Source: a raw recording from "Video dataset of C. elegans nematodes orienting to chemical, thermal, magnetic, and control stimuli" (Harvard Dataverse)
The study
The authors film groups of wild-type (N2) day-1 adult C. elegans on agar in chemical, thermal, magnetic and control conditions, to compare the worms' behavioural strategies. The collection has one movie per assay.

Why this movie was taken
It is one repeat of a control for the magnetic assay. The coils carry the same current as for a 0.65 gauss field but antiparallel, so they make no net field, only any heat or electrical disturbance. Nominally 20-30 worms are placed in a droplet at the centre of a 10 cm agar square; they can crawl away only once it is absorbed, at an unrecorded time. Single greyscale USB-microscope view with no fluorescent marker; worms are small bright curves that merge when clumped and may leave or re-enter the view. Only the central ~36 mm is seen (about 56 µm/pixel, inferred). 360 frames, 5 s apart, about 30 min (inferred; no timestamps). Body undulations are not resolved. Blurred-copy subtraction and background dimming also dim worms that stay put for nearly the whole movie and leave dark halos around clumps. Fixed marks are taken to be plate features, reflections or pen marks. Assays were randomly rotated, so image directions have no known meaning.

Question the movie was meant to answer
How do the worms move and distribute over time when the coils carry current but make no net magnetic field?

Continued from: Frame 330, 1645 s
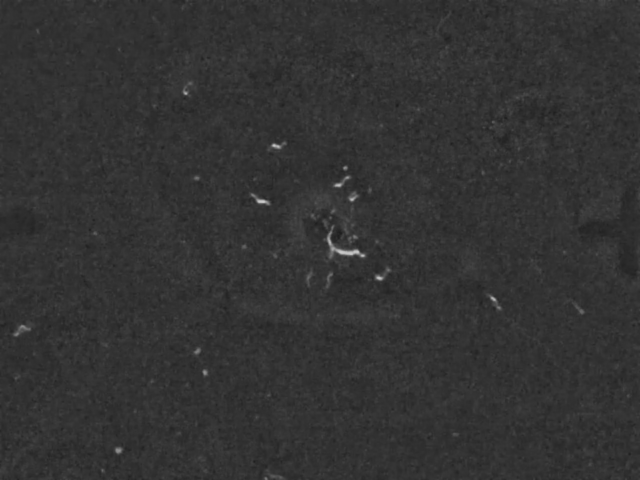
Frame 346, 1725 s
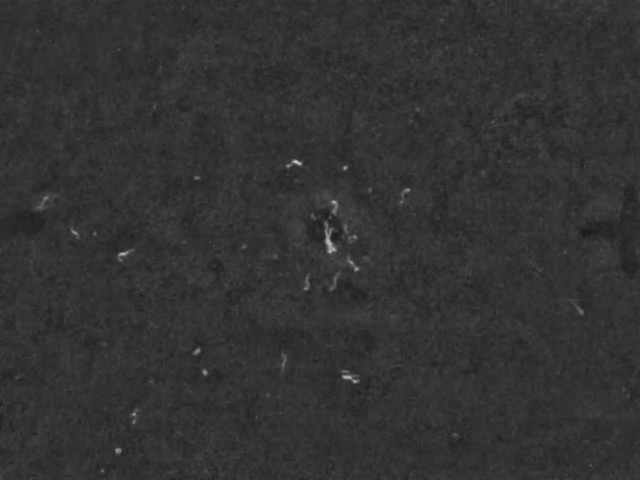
The core loses its long arm and is now probably two or three linked worms. By 1660 s the arm of the L has come off as two bodies lying nearly end to end. They lie side by side at 1670 s and part by 1685 s, so contact alone did not bind them once outside. The remaining strand keeps flexing and forking, but stays 1.5–2 mm long, probably held by residual moisture or body contact.

About seven separate worms crowd within 4 mm at 1685 s without forming a new clump, which argues further against strong mutual attraction. By now several have moved away, and about twelve are separate, including one just beside the core.

Distant worms combine long runs with redirection. One balls up about 14 mm out at 1660 s, then returns toward the edge at about 0.27 mm/s, consistent with a reversal or sharp turn. Another curves outward at 0.2–0.28 mm/s, and a third leaves on the opposite side at similar speed, while two have entered elsewhere. No common heading emerges.

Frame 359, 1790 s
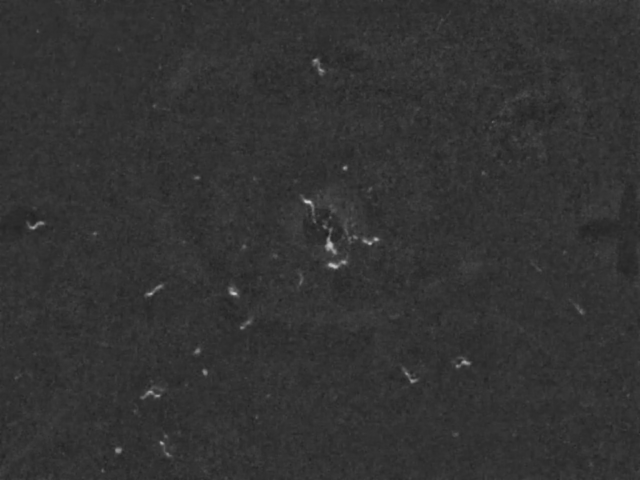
The last linked worms take in neighbours and let them go again, leaving a smaller core. It is about 1.5 mm long until 1745 s, then sprouts several arms by 1770–1780 s, as a worm lingering beside it probably touches back in. By now three bodies lie at or just beyond its edge, and what remains is probably one or two worms, perhaps slowed by leftover moisture.

Outside, two worms overlap at 1745 s but are apart by 1760 s, so brief contact still does not bind them. About thirteen are separate or nearly so; others have probably left the view.

Reversal-and-turn steering persists. One worm runs onto the emptier side, backtracks around 1770 s, then resumes outward to nearly 10 mm. Another nearly stalls at 1760–1770 s before running at about 0.27 mm/s, and one near the edge curves back inward. Distant worms remain mostly on one side, but headings differ. This fits individual exploration, though one control repeat cannot rule out a weak heat or electrical influence.

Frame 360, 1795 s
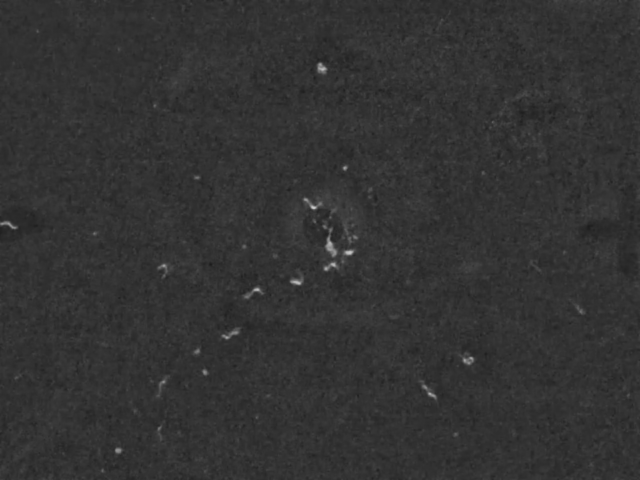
By the last frame the worms are mostly independent crawlers, each in its own phase of run and turn, with little left of the starting group. The core hardly shifts in 5 s and is probably one or two slow or loosely held worms. One body at its edge has pulled clear without leaving, while another runs back to it at about 0.28 mm/s, so returns continue to the end. About thirteen are separate, as at 1790 s; the rest of the release group is probably out of view.

Two worms tighten into balls at once, about 10 mm from the core on different sides, consistent with sharp turns rather than a shared response. Others run at 0.2–0.3 mm/s, two clearly outward and at least two inward.

Over 30 minutes, release was gradual, uneven and reversible, probably paced by drying liquid, followed by individual exploration with no common heading. Most visible roamers still lie toward one side, which one control repeat cannot attribute to chance, release history or a weak heat or electrical effect.

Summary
C. elegans crawls by passing dorsoventral bends along its body, and its nervous system alternates forward runs with reversals and turns. At 0 s the worms are packed in a clump about 1.7 mm across, probably held by liquid. One worm pulls free at about 125 s, explores and returns by 225 s. The clump opens unevenly from about 320 s and splits in two by about 435 s; several worms get out together between 480 and 505 s. This suggests the liquid fails first on one side, although it cannot be seen. Release stays reversible: worms leave, explore and often rejoin, with about four to eleven free between 790 and 1345 s. The group then frays into strands, leaving probably one or two slow or loosely held worms in the core by 1795 s, with about thirteen separate. Once free, worms pause, curve or run, commonly at 0.1–0.3 mm/s. Some ball up and redirect, consistent with the sharp turns known in this species. Contact alone rarely binds worms outside the group, so residual moisture is a likelier hold than mutual attraction.

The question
The movie answers this partly. With current flowing but no net field, the worms change from one clump (0 s) to clusters with a few roamers (650 s), a persistent group with seven free worms (1045 s), a fraying core with nearby worms (1525 s) and mostly independent crawlers (1795 s). Headings stay mixed and returns continue, so no common direction is evident. Yet roamers often lie mainly on one side: about 60–65% of worm positions 4–12 mm from the release point fall in the same half. Four other controls, three with the same coil current and one with the field cancelled, show comparable imbalances, not all toward the same side of the image, so a few slowly turning worms may be enough to produce one. Single worms are also known to hold an individual heading for tens of minutes without any stimulus (PMC3818405). In those controls sustained release also began later, at roughly 775–1340 s against about 490 s here, which suggests that escape from the droplet strongly shapes spread within 30 minutes. Lost identities, worms leaving the 36 mm view and the lack of a no-current comparison mean that chance, release history and a weak heat or electrical effect cannot be fully separated.

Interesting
First, worms rejoin the group, but free worms that crowd or touch (1685, 1745–1760 s) soon separate, and one probably brushed past the group itself without being held (940–945 s). This could mean that water films at the release site hold bodies together, with little social attraction, as N2 is known to aggregate weakly (PMC6522220). I am moderately confident. Varying agar dryness and comparing N2 with strongly aggregating npr-1 mutants would test it.

Second, mostly stationary specks appear where the clump had been (650 s onward), and a second patch is exposed where its dense end lay (by about 1165 s). They could be eggs laid during confinement, but wild-type worms strongly suppress egg laying without food (PMC12002139), single eggs are near the resolution limit, and debris carried in the droplet is at least as likely, so confidence is low. Imaging the spot at higher magnification, before release and again after a day for hatchlings, would decide.

Third, some worms sweep long arcs, one through about 180° by 850 s, while others redirect by balling up. This could reflect two steering modes, a sustained dorsoventral bending bias and discrete sharp turns. Confidence is moderate for the different paths, low for the mechanism. High-resolution tracking of single worms, scoring posture and repeating individuals, would show whether bias is stable.

